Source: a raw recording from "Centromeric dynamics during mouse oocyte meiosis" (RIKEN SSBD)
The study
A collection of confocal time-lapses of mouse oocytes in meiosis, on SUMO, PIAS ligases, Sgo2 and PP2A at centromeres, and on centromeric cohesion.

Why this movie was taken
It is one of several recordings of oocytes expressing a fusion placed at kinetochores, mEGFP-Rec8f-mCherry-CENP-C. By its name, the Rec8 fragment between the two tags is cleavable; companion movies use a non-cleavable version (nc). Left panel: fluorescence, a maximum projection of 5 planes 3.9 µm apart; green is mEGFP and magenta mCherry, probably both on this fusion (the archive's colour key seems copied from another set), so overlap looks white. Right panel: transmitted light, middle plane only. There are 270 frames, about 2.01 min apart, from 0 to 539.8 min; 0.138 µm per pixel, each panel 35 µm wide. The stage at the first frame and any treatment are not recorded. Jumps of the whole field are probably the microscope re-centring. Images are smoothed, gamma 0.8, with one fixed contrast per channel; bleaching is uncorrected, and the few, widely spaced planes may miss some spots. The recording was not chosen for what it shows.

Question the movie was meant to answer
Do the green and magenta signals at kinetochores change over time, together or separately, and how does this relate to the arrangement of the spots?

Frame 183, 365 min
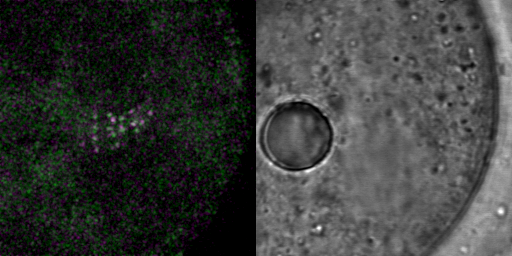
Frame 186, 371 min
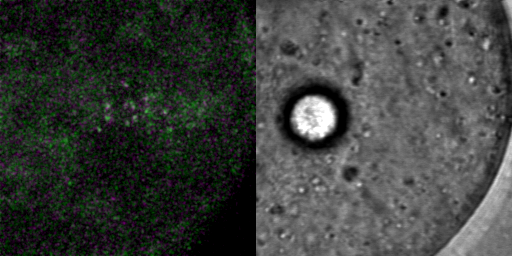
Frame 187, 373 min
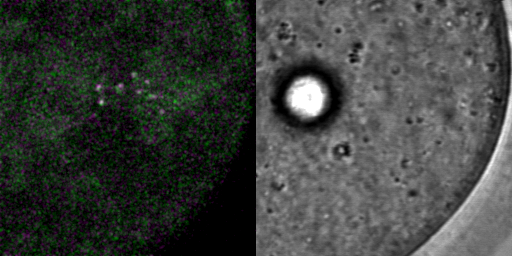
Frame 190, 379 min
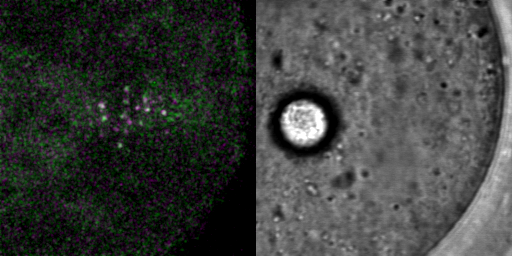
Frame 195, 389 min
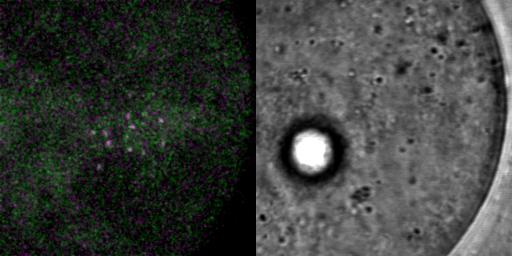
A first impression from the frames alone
Meiosis II spindle swings to and past perpendicular to the cortex with no anaphase II. Frames: the clear zone lies on one side of the plate at 339 to 365 min, points nearly straight at the nearest cortex by about 431 min, and swings past it by 508 to 540 min, while sister-like pairs keep about 1.6 µm spacing and the ratio holds. Established: the mouse metaphase II spindle is normally held parallel to the cortex and rotates after activation. Inference: rotation here looks uncoupled from sister separation, possibly through weak anchoring, partial activation or imaging stress. A change of tilt in depth could exaggerate the angle.

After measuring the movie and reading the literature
Arrested egg spindle slowly turns half a circle
In two mouse eggs waiting at the second meiotic division, the chromosome spindle slowly turned (about 170 degrees in one, 60 to 125 in the other) over hours while sister chromatids stayed paired, but the flattened movies cannot show whether it stood upright to the egg surface or turned while lying flat beneath it.

First the limit: whether the spindle ever stood perpendicular to its nearest cortex cannot be tested here. The fluorescence is a maximum projection of five planes and has lost the sign of depth.

What is seen is a slow turn. After the first division this oocyte formed a metaphase II plate that lasted to the end. Its sister-kinetochore axis turned by about 170° between 309 and 534 min, well above a scattered-spot null; the plate turned about 150° and the granule-poor zone about 142°. The in-plane cortical normal turned by about 35°. Sisters did not part, and the separase-sensitive green/red ratio, 0.50 in frames 86-96, stayed at 0.87-1.08.

The pairs foreshorten as the axis points at the lateral cortex. A tilted-plane fit beats flat rotation in 14 of 14 bootstraps, with the short direction at -11° to -16°, close to the cortical normal at -8° to -16°. An earlier under-searched bootstrap was unstable. Flat-rotation simulations did not produce foreshortening. Hence the axis leaned about 47° in depth at the moment that looks 'perpendicular'. Two poses fit equally: a spindle swivelling parallel to a cortex that leans out of the image, or a swing to perpendicular. The known parallel arrest favours the first (0.45). Section geometry in the second oocyte, with an assumed size, favours the other (0.35). In the main movie geometry decides nothing.

The turn repeats in one other oocyte, the only one of five other movies with a trackable long metaphase II. It carries the non-cleavable sensor, shares the recording date and turns the same way, by 60-128° depending on the model. Thus the count is two oocytes on one date, and cleavage of the sensor is not required. Both contain an oil droplet that goes round the plate in the same sense, so rolling of the cell or cytoplasm is a real alternative; granule tracking could not decide, and the droplet in the second oocyte stalls while the plate turns on. A mainly metaphase I movie also gave an apparent turn, the other way.

The nearest work opened, PMC8448345, describes parallel MII spindles, rotation in anaphase II after activation, and peripheral spinning in PLK1-inhibited activated oocytes. What remains is a slow turn with sisters still paired; I did not find it in print, with searches limited to open titles and abstracts and the source paper unavailable. Weak anchoring, imaging stress and activation are untested causes; activation is unlikely. Depth-resolved imaging of tubulin, cortex and first polar body would decide.

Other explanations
1. True swing to or past perpendicular without anaphase (weak anchoring). For: axis and clear zone cross the lateral cortical normal; mut_L2 geometry prefers it. Against: it contradicts the known parallel arrest; no depth data. Probability 0.35.
2. Whole-oocyte or cytoplasm roll about an axis near the cortical normal, perhaps driven by a buoyant oil droplet (a subcase, about half, of the best explanation). For: in 2 of 2 turning oocytes the droplet moves round the plate in the same sense, 171° to 260° (main, frames 174-258) and 1° to 89° (mut_L2, frames 106-226), with focus changes. Against: granule tracking gives only about 28° in plane by medians, but residuals exceed 2 px and many frame pairs failed, so it cannot exclude it; in mut_L2 the droplet stalls at 77-89° while the plate goes on turning.
3. Partial activation: no second green/red drop, no spacing rise, no second polar body seen in the field. Calcium and cyclin B not measured. Probability 0.05.
4. Projection or analysis artefact. A turn of field or noise is unlikely: three measures agree and the scattered-spot null fails. Projection can create the apparent 'perpendicular' pose, which is the main doubt. The clear zone is a poor pole marker: it flips sides in mut_L2 between frames 154 and 162. Probability that the turn itself is false: under 0.05.
5. Imaging stress, expression, injection: untestable here.

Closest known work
PMC8448345 (opened, passages only): MII spindle held off-centre and parallel to the cortex; after ethanol activation it rotates in anaphase II; with Bi-2536, 10 of 35 activated oocytes had spindles that spun around the cell periphery. Same: large spindle rotation, one kind staying parallel. Differs: activated, sisters separating, imaged over about 2 h. Left as new: a turn of 60-180° over hours with sisters still paired, in 2 oocytes.
PMC6680117 (opened, passages only): 3D centromere tracking in mouse MII; inter-centromere distance 1.6-1.7 µm, pairs parallel to the spindle axis. Supports the use of pairs as an axis marker (here 1.84 µm fitted). The passages seen do not treat spindle orientation to the cortex.
PMC3179692 (abstract only): cortical cap and ring forces in polar body extrusion; no turn during arrest in the abstract.
PMC8629431, PMC8013787 (abstracts only): REC8 cleavage and deprotection; no spindle orientation in the abstracts.

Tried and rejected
Cortex by nearest ray: unstable, replaced by circle fits. Satellite picking without continuity: outliers around frames 206-230, replaced by a tracked axis with a null. Granule flow: recovers a synthetic 2° turn (1.95°) but is inconclusive in the movies. First bootstrap of the tilted-plane fit was unstable (ratio 0.32-1, direction 30-168°, turn 89-187°, 6 runs) and the real-data fit reached only 2.94, below the 3.25 already found, so the search had not converged; with more starts, three window offsets and 14 + 8 bootstraps it was stable. Frame bootstraps resample the same cell and do not measure variation between oocytes; the flat simulations used the weaker search and idealised noise. Droplet finder missed the droplet at main frames 150 and 162 and mut_L2 66 and 86. Control against uniqueness: in 160224 mut_L5, mainly MI, the tracker also gave a turn, clockwise, net -305° (score 2.48 vs 1.2) with the cortical normal moving about 100°. MI of the main movie gave none above null (1.57 vs 1.49).

